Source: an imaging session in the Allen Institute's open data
# A restless eye and a steady cortex: excitatory neurons in deep layer 2/3 of mouse V1

The mouse in this session had its head fixed, but its eye would not stay put. In just under an hour it made about 400 saccades, quick sideways jumps after which it held the new direction of gaze for seconds. The neurons of its primary visual cortex (V1) registered this in two ways. Their receptive fields were carried across the screen, so that the same film evoked a different response depending on where the eye pointed. A few cells also reported which way the eye had jumped, even when the screen was blank.

Half an hour of elapsed time, by comparison, changed almost nothing. Part of what looks like unreliability in these neurons is a faithful response to an image that has moved on the retina.

## The circuit and the experiment

Signals from the retina pass through the thalamus and enter V1 mainly in layer 4, which drives layer 2/3. Each excitatory neuron there responds to a small region of the visual field, its receptive field. It also receives inhibition driven by the surrounding scene, feedback from other areas, and signals about the animal's movement and arousal. The cells recorded here lay 242 to 322 micrometres deep, in lower layer 2/3 and probably the top of layer 4, close to where that handover takes place.

The session belongs to the Allen Institute's V1 Deep Dive project. The mouse, a female about six and a half months old, made the calcium indicator GCaMP6s in its excitatory neurons, which therefore brighten when they fire. Six planes were imaged six times a second. Many cells appeared in more than one plane, and counting each once leaves about 1,135 neurons. Responses are given as percentage changes in fluorescence after subtracting the glow of surrounding fibres, the neuropil.

The mouse had no task and ran on a wheel about 16% of the time. It saw drifting gratings that filled the screen or a 30-degree patch, flashed spots, flashed photographs, 30 showings of a 30-second film, and five minutes of plain grey. The tissue began to respond about 0.1 second after a grating appeared. The film engaged 77% of the cells, whereas 35% were tuned to gratings and 15% had a receptive field that spots could map.

## Receptive fields travel with the eye

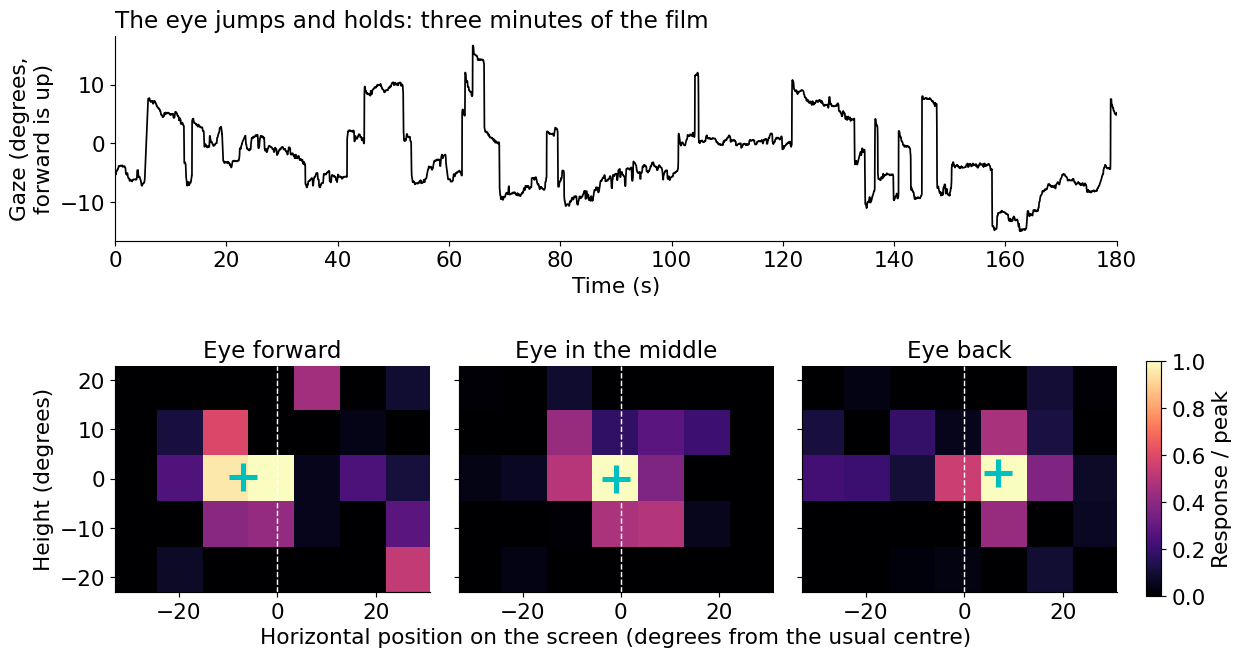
*Top: horizontal gaze during the film. Bottom: the pooled receptive field of 174 cells at three eye positions. Crosses mark its centre.*

Saccades came about seven times a minute: 15 a minute during running and four a minute at rest. For comparison, Miura and Scanziani (2022) counted about three a minute in their head-fixed mice. The typical jump was 9 degrees forward, towards the nose, or 7 degrees backward. Gaze spent nine-tenths of the session within a band 17 degrees wide. These angles and directions are inferred from how the receptive fields moved, because the eye camera had no independent calibration.

Such shifts are large for this piece of cortex. The pooled receptive field of the 174 mappable cells was about 22 degrees wide at half its height. Between the most forward and the most backward fifth of eye positions, its centre moved 14 degrees sideways and less than one degree vertically. It kept its width, and it moved just as far when the mouse was sitting still.

Individual cells behaved the same way. Allowing for gaze improved the prediction of responses to held-out spots in 88% of them, raising the average correlation between prediction and response from 0.13 to 0.17. An eye trace taken from the wrong time lowered it to 0.12.

The mechanism is the expected one: V1 neurons are wired to places on the retina, and the retina turns with the eye. The notable thing is the size of the effect. In a supposedly stationary animal, the patch of screen that this circuit examined wandered by about two-thirds of its own width.

## Gaze changes the response far more than time does

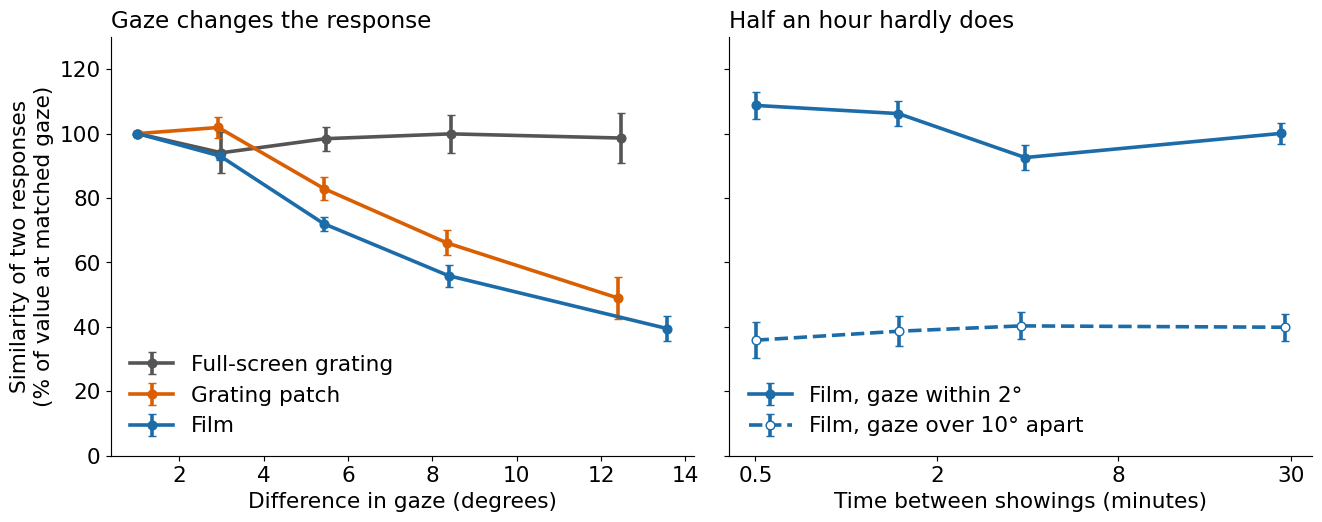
*Similarity between population responses to two showings of the same stimulus, against the difference in gaze (left) and the time between showings (right). Bars are standard errors.*

Each half-second of the film evoked a pattern of activity across the cells. When the resting mouse saw the same moment twice with its gaze matched to within 2 degrees, the two patterns correlated at 0.112. The figure is low because single responses are sparse and noisy. When gaze differed by more than 10 degrees, as it did in about a fifth of comparisons, the correlation fell to 0.044. The circuit had lost 61% of its repeatability. The loss was similar when pupil size was matched and no saccade had occurred for three seconds.

The gratings show why. A drifting grating that fills the screen delivers essentially the same stimulus wherever the eye points, and responses to it were indifferent to gaze: 0.250 when gaze matched and 0.247 when it differed widely. The same grating confined to a patch slides on and off receptive fields as the eye moves, and its correlation halved, from 0.243 to 0.119. Eye position thus mattered when it changed the image falling on the receptive fields. A general change of brain state would have disturbed both kinds of grating response. A small gaze effect, about a sixth of the total, did remain between different moments of the film. It could reflect the film's fixed layout or a true signal of eye position.

Time did little. Showings of the film 30 seconds apart correlated at 0.082, and showings about half an hour apart at 0.080. With gaze matched, a slight decline appeared, from 0.121 to 0.112.

Single cells also kept their preferences. Of 139 cells tuned to the direction of the patch in its first block, 74% preferred a direction within 30 degrees of the original some 35 minutes later. For full-screen gratings, 80% of 71 cells did so after 45 minutes. Chance is 25%, and alternate trials drawn from the same period agreed in only about 80% of cells. Measurement noise therefore explains nearly all the apparent change.

Other work has shown that changes in behavioural state can pass for drift in the neural code (Sadeh and Clopath, 2022). In this mouse gaze was a strong source of variation, and the tuning beneath it held steady. One hour says nothing about drift over days.

## A few cells report the direction of a saccade on a blank screen

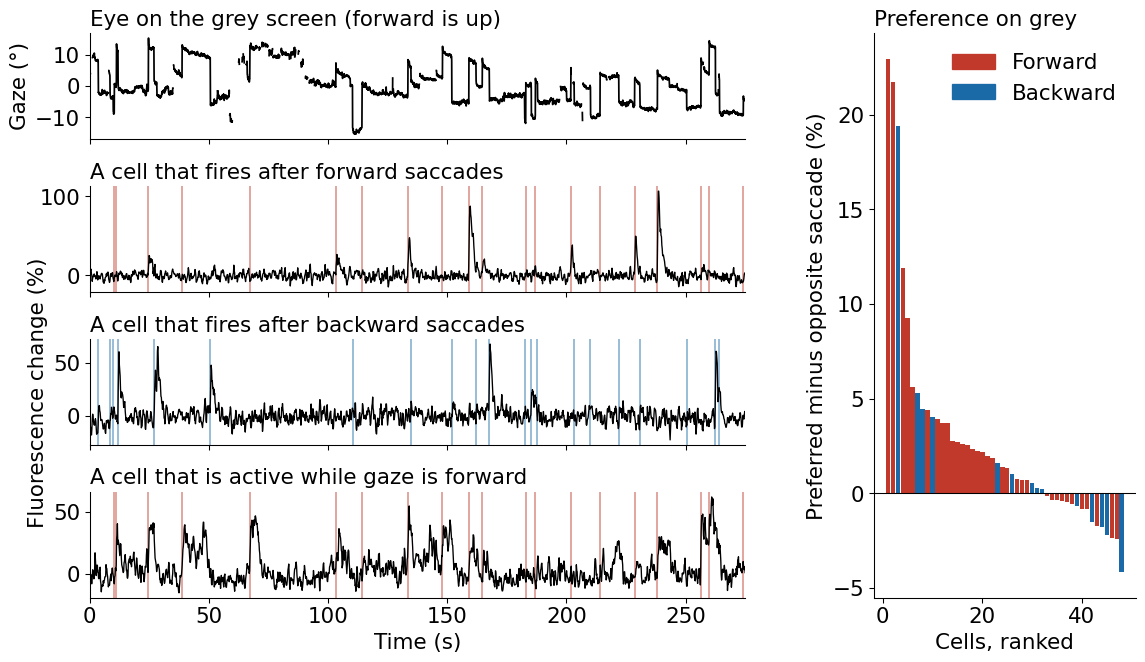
*Left: gaze and the three most selective cells during the grey period. Red lines mark forward saccades and blue lines backward ones. Right: all 48 cells that preferred one direction during the rest of the session, ranked by how strongly they kept that preference on grey.*

Saccades excited 137 cells, 12% of the population, and suppressed only three; chance would give about six of each. Activity rose 0.1 to 0.2 second after the eye moved, by 0.42% averaged over all cells. Some of this must be visual, since a saccade sweeps the image across the retina. Yet on the grey screen the rise was still 0.34%. Two-thirds of saccades came with a movement of the wheel, but wheel movements without a saccade produced no such rise.

Sixty-one cells distinguished the two directions, where about 11 would by chance. Forty-two favoured forward saccades and 19 backward ones, and the two kinds were intermingled. The population pattern learned from the rest of the session correctly gave the direction of 38 of the 45 saccades made during the grey period, including 16 of the 18 made without running.

On the grey screen, strong signals were confined to a handful of cells. Of 48 cells with a preference during the rest of the session, 13 repeated it reliably there, and five supplied two-thirds of the summed difference between directions. Even these fired after only about half of their preferred saccades. One stayed active while gaze was held forward, so it followed the position of the eye more than the jump.

Movement of the body or brain is a serious rival explanation. Bright cells dimmed briefly at the instant of a saccade, and both the wheel and the neuropil carried information about its direction. But with those two influences removed, the cells still gave the direction of 34 of the 45 saccades. The most selective cells also produced large, slowly fading calcium transients, as firing does.

A possible source is known from other work. Miura and Scanziani found that mouse V1 receives a direction-specific saccade signal from the pulvinar, a higher-order nucleus of the thalamus. It enters the upper layers and survives silencing of both retinas. The cells here may receive that input. This session cannot prove it, because the edges of a grey screen still move across the retina.

The cells gave little warning of action. In the two-thirds of a second before a saccade, its direction could be read 57 to 58% of the time, at the edge of chance, against 81% just afterwards. A lead of tens of milliseconds, which electrodes have detected, is too brief to establish with this imaging. Nor did population activity rise ahead of running. In the last second before 31 starts, it changed by 0.03 ± 0.15%. Saccades clustered at these starts, but only from about 0.3 second before the wheel turned, as if eye and body were launched together.

## A screen full of stripes adds no net activity

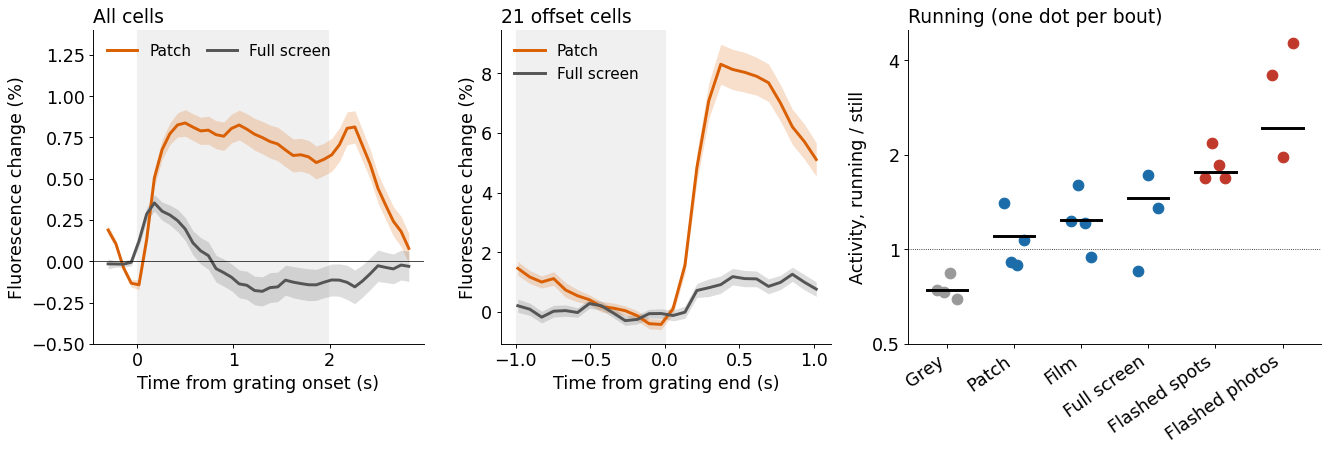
*Left: the average cell's response to gratings, with the stimulus period shaded. Middle: offset cells chosen in the first patch block and shown in later blocks. Right: the effect of running under each stimulus; black bars pool all running.*

A grating patch raised the average cell's fluorescence by 0.66 ± 0.08% above the brief gap before it. The same gratings spread over the whole screen produced a brief rise and then a dip, for a net change of −0.06 ± 0.07%. This held both early and late in the session, and in the uncorrected fluorescence. Eight blank trials of each kind sharpened the contrast: omitting the patch left activity 1.8 percentage points lower, whereas omitting the full-screen grating left it 0.9 higher. Stripe width mattered too. Coarse stripes gave 1.3% in the patch and 0.2% at full screen, and fine stripes 0.1% and −0.3%.

The flat average hides a selective response. Seventeen percent of cells were tuned to full-screen gratings, against 28% for the patch, and their gains were cancelled by small losses elsewhere. Cells tuned to the patch responded 61% less when their preferred grating filled the screen, while cells tuned to the full screen responded about a third less to the patch. Across all cells, the response to the best full-screen grating was about 30% smaller than to the best patch. Full-screen tuning also thinned with depth, from 20% of cells in the upper four planes to 9% in the lowest two, while patch tuning fell only from 30% to 23%. Poorer signal at depth may contribute.

The likely cause of the weak full-screen response is surround suppression, although the two sizes came in separate blocks and adaptation may contribute. In layer 2/3 this suppression is known to depend partly on somatostatin interneurons, which pool excitation over a wide area and inhibit their excitatory neighbours (Adesnik and colleagues, 2012). Those cells were not recorded.

The patch also seems to have sat about 13 degrees to one side of the pooled receptive field. It tuned 40% of the cells on the better-aligned side of the imaged region and 15% on the other. Many cells therefore probably saw its edge, so the comparison mixes the effect of size with that of a border. Of the 83 cells tuned only to the full screen, about three-quarters lay on the poorly aligned side, where the patch may simply have missed them.

## A separate group fires when the patch disappears

Thirty-four cells, 3% of the population, became active when the patch vanished. Their response began 0.1 to 0.2 second after its end, as prompt as an ordinary visual response. Only two of them were among the cells tuned to the patch while it was on.

The role was a lasting one. Of 21 such cells identified in the first patch block, 20 responded again in the second, with an average rise of 7.7%. The end of a full-screen grating gave them only 1.0%. They responded more after fine stripes than after coarse ones, 9.6% against 5.7%, although fine stripes drove the population as a whole much less.

One guess is that these cells are held down by inhibition during the patch and escape when it ends. Their weak response after full-screen gratings counts against the simplest version, in which any suppression yields a rebound. They may instead receive a visual signal for local change that is itself subject to surround suppression.

The ends of whole blocks fitted the contrast between stimuli. Six blocks were followed by at least eight seconds of grey, and population activity fell after five. It rose, by 1.9 percentage points, only after the full-screen gratings. That is a single event, but it is what release from suppression would look like.

## Running amplifies flashed images but not the blank screen

At rest the average cell spent only 0.6 to 1.4% of its time in a large calcium transient. Running, with the arousal that accompanies it, multiplied that share by 2.4 during flashed photographs and by 1.8 during flashed spots. The factor was about 1.5 for full-screen gratings, and only 1.2 for the film and 1.1 for the patch.

On the grey screen the factor was 0.74, a fall at the edge of statistical reliability, although all four running bouts lay below the resting level. Mean fluorescence fell more clearly, but widening blood vessels can also dim the image. Even at rest, fluorescence on the grey screen was lower when the pupil was wider, with a correlation of −0.57.

One bout happened to outlast the flashed spots by about five seconds. When the screen went grey, the share of strongly active cells fell from 2.7% to 0.3%, although the mouse sped up from 14 to 23 centimetres a second. Running by itself could not sustain the activity.

The mouse's behaviour was similar under all the stimuli: running speed averaged 18 to 28 centimetres a second, and the pupil widened by 25 to 37%. Setting aside the moments after saccades left the pattern intact. Still, each stimulus had only three or four sustained bouts, and those for photographs all fell in one five-minute block. A more conservative estimate of firing gave a narrower range of factors, from 0.85 on grey to 1.35 at most.

Running is known to affect excitatory neurons more during visual stimulation than in darkness (Pakan and colleagues, 2016). It also weakens surround suppression (Ayaz and colleagues, 2013), which may explain why full-screen gratings gained more than patches. The especially large gain for flashed images is a tentative addition from this session. A plausible guess is that arousal quiets the circuit's own spontaneous activity while strengthening its response to abrupt input. Images that change three times a second would then benefit most.

## What this piece of cortex does

In this one mouse, neurons near the bottom of layer 2/3 described a small region of the retinal image with tuning that held for the hour. On average they favoured a local pattern over a uniform expanse of it, and a few marked its disappearance. The animal's actions entered in distinct ways. Gaze chose which part of the scene the cells saw, saccades left a trace of their direction in a small minority, and running scaled the response by an amount that depended on the stimulus. An area reading these cells would need to know about the eye to tell a change in the world from a change in gaze. Some of that information was already present in the same population.

